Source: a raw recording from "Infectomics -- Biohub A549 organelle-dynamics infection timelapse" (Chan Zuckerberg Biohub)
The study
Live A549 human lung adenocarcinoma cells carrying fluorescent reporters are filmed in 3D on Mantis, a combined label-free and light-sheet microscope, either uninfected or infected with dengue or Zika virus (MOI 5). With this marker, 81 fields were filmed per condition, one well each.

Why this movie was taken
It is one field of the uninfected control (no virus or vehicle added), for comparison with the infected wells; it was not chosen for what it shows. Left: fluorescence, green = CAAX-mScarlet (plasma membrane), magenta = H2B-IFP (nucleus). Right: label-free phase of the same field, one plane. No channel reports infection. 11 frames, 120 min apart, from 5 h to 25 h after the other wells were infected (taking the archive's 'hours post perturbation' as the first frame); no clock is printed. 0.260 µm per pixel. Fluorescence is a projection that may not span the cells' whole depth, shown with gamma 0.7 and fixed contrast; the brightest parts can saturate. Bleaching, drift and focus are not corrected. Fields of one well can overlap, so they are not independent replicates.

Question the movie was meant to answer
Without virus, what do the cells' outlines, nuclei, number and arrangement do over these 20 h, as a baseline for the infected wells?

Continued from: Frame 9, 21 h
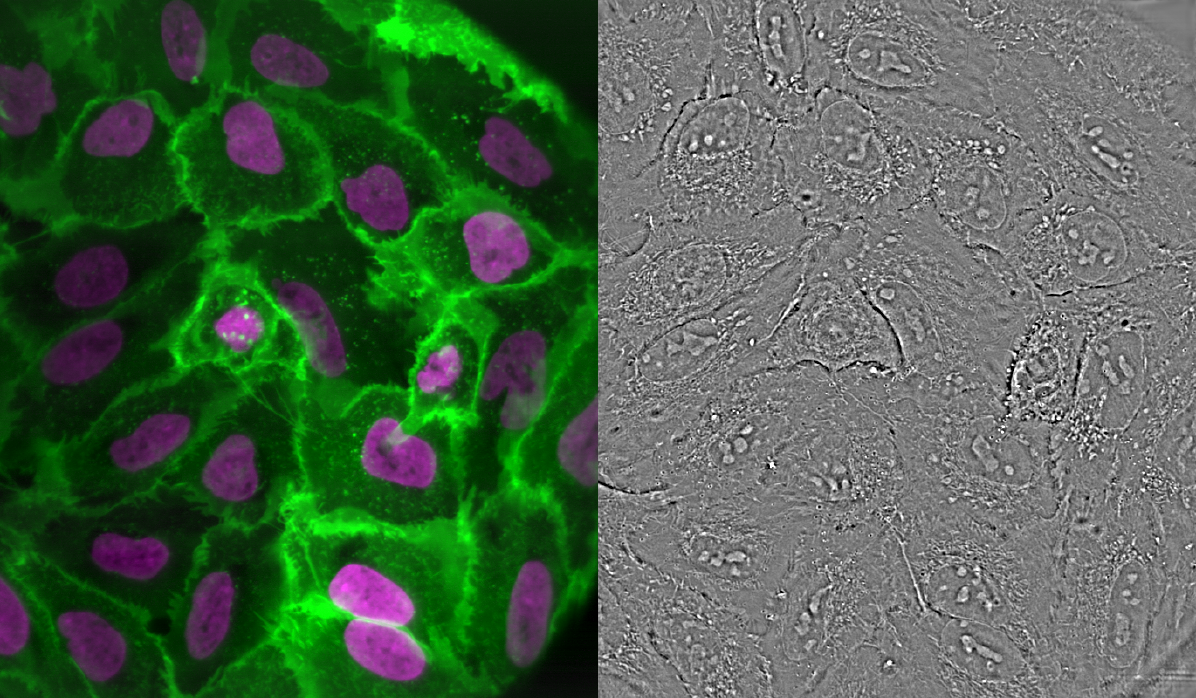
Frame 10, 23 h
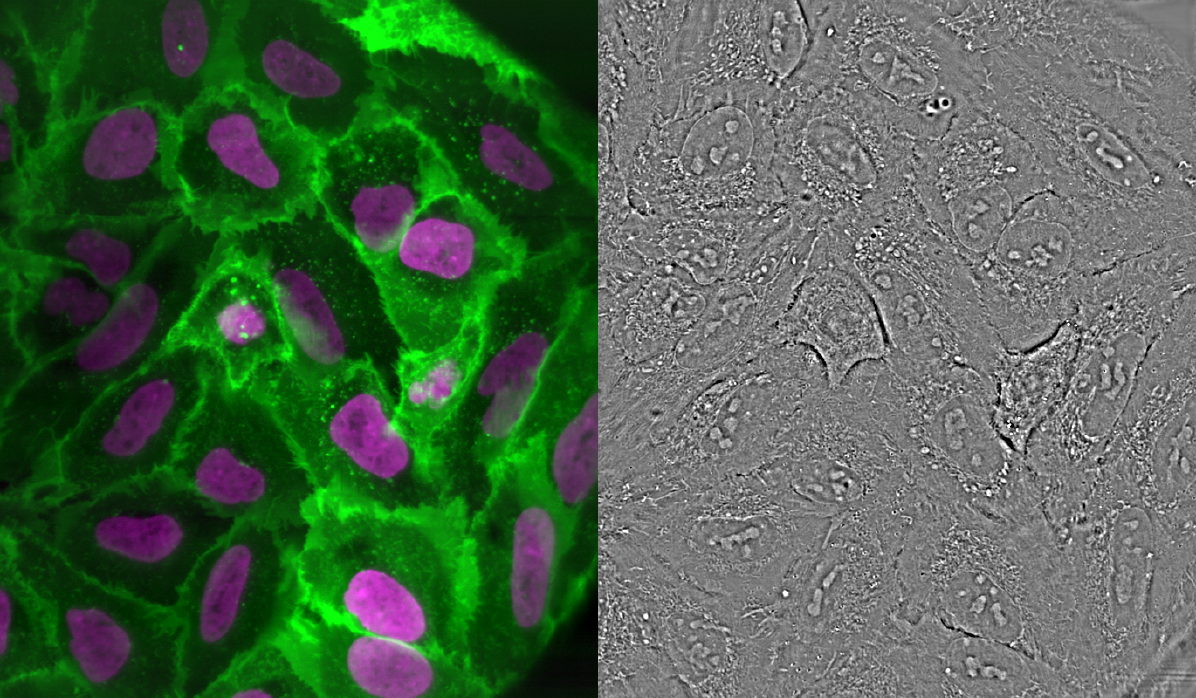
A cell left of the compact pair has probably divided. At 21 h two oval nuclei lay there; now there are three. The upper one, whose nucleoli had faded at 21 h, has been replaced by two smaller, dim, irregular nuclei with nucleoli visible again in phase, as in early G1. The two together carry about the same H2B signal as the single nucleus did, and a CAAX-mScarlet border now runs between them, so division is much more likely than a cell crawling in from the left margin. No mitotic plate was caught.

The neighbour above the right compact cell has carried its nucleus leftward against another and spread a broad lamella down into the space between them, so cells still rearrange near confluence. The notched nucleus below has lost most of its indentation as the overlying membrane withdrew, supporting a reversible deformation by its neighbour.

The compact cells look more strained. The left has concave, dark-edged sides, suggesting tension between anchored corners, and larger CAAX-mScarlet vesicles around its small, rounded nucleus. The right's nucleus is lobed beneath membrane signal. Stress is plausible, but neither nucleus has condensed: each keeps nearly the same size and H2B brightness as at 21 h. Both cells remain attached, with no clear blebbing or lysis.

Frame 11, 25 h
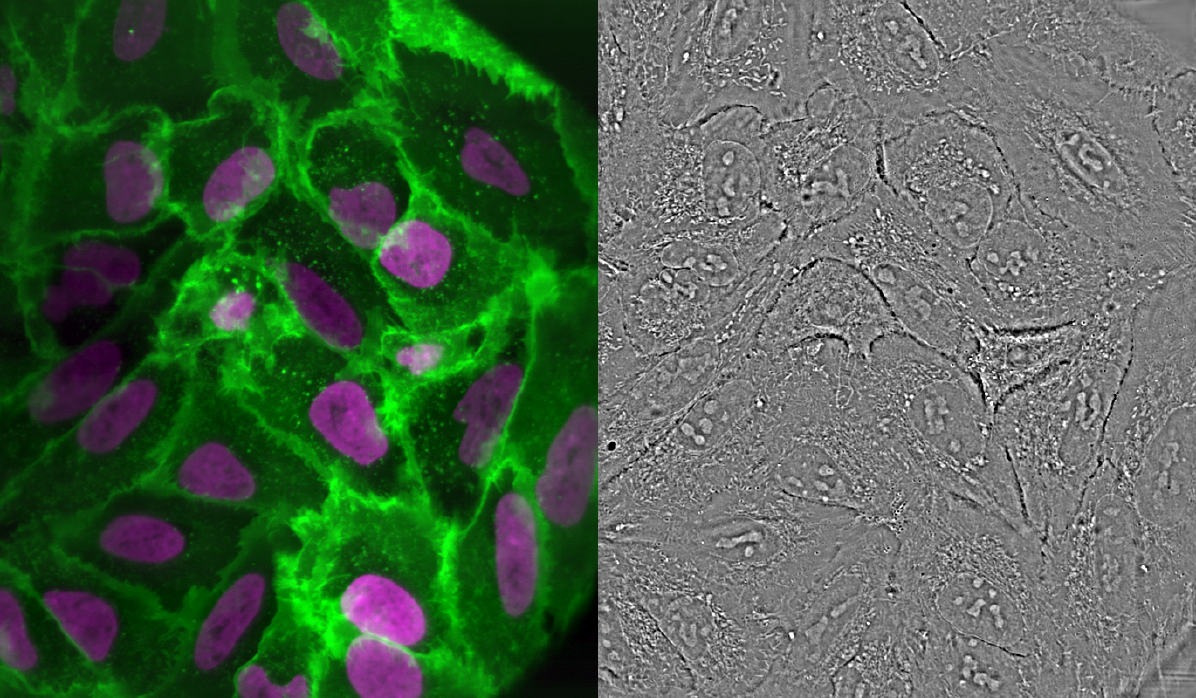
The near-confluent sheet keeps rearranging. Above the left compact cell, a neighbour has carried its nucleus downward, and this has changed from notched to oval; the nucleus to its left has narrowed and become indented. To the right, a spread cell now meets its neighbour along a long, straight edge, probably under tension.

The two dim nuclei left of the compact pair now touch or overlap in projection, but a thin CAAX-mScarlet border still runs between the two cells and phase resolves two outlines. They are therefore probably two daughters lying partly over one another rather than one binucleate cell; unlike earlier daughters they have not moved apart.

Both compact cells have smaller nuclei overlain by membrane. The right cell's lobes have drawn into one clump as its body contracted between corner attachments. Yet neither nucleus has brightened as it shrank, so chromatin condensation is not shown, though part of each nucleus may lie outside the projected depth. In HeLa cells carrying an H2B reporter, dying nuclei were recognised by shrinking with rising signal, or swelling with falling signal (PMC7502055). Neither cell has detached or lysed.

Without virus, then, this field shows gap closure, several probable divisions, nuclear lobing that is partly reversible and two persistently abnormal cells, but no confirmed death.

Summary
Uninfected A549 cells behave as a loose epithelial sheet that crawls, spreads and divides to fill free space. At 5 h they form islands with spiky, ruffled edges, beside large cell-free areas. Contacts form and break from 7 to 13 h, as expected when protrusion and adhesion compete with contraction. Two cells probably divided between 9 and 11 h: compact, blebbed pairs with small nuclei replaced single cells, then flattened by 13 h as their nuclei enlarged. The open area narrowed by 15–17 h and its last oval gap closed by 19 h, when another probable pair of daughters appeared. A further cell, probably in prophase at 21 h, had become two by 23 h, with a membrane border between them and the mother's H2B signal shared out. A possible division by 21 h is less certain. Near confluence, neighbours still exchange positions and deform nuclei.

Two compact cells behaved differently. They shared a border until 13 h, separated by 15 h and never spread durably; by 25 h both had small nuclei and strongly drawn-in bodies. No cell death was confirmed.

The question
The movie answers this partly. Outlines and arrangement are clear: islands with free, ruffled edges (5 and 11 h) become a nearly continuous sheet that keeps rearranging (15, 21 and 25 h). Smooth nuclei become commoner, from about a quarter of whole nuclei at 5 h to over half from 17 h on. Visible nuclei rise from roughly 20 at 5 h to 22 at 11 h, 25 at 21 h and 26–27 at 25 h. These counts are approximate: cells cross the field's edges, nuclei overlap, and the projection may miss some.

Two-hour sampling caught one probable prophase but no plate or anaphase, so divisions are inferred and no rate follows; another field of this well does show separating chromosomes. One field cannot establish baseline death. The rounded cell seen at 5 h may simply have flattened by 7 h.

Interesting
1. The two compact cells stay small while their neighbours spread. They could be stressed, dying slowly, or being squeezed out by crowding. Persistent abnormality is well supported; the cause is not. Their nuclei lose and regain much of their H2B signal within two hours, probably because parts lie outside the projected depth, so apparent shrinkage is weak evidence of dying, and neither nucleus brightens as a condensing one should. The probable micronucleus in one is not specific either: a well-spread neighbour carries a similar body from 13 to 25 h, and in HeLa cells most micronuclei simply persist (PMC7502055). Longer imaging with caspase and membrane-integrity reporters, plus full-depth stacks, would separate these.

2. Lobed nuclei can become smooth within hours: two bright nuclei low in the sheet did so by 9 and 13 h, and one indentation eased as overlying membrane withdrew by 23 h. But a nucleus born lobed by 11–13 h still has a cleft at 25 h, so some shapes may be set as the nucleus reforms after mitosis, others by neighbour pressure or cytoskeletal tension. Lobing alone would be a poor infection readout. I am confident of both outcomes, less so of cause. Lamin and actin reporters with myosin inhibition could test it.

3. Two neighbouring cells with bright H2B-IFP at the bottom of the sheet seem to stay together from 5 to 25 h without visible division, ending with nuclei pressed along a shared border. They may be related cells cycling slowly or arrested, perhaps linked to high reporter expression. Confidence is low to moderate. Frequent tracking with a FUCCI cell-cycle reporter, compared across expression levels, would test this.

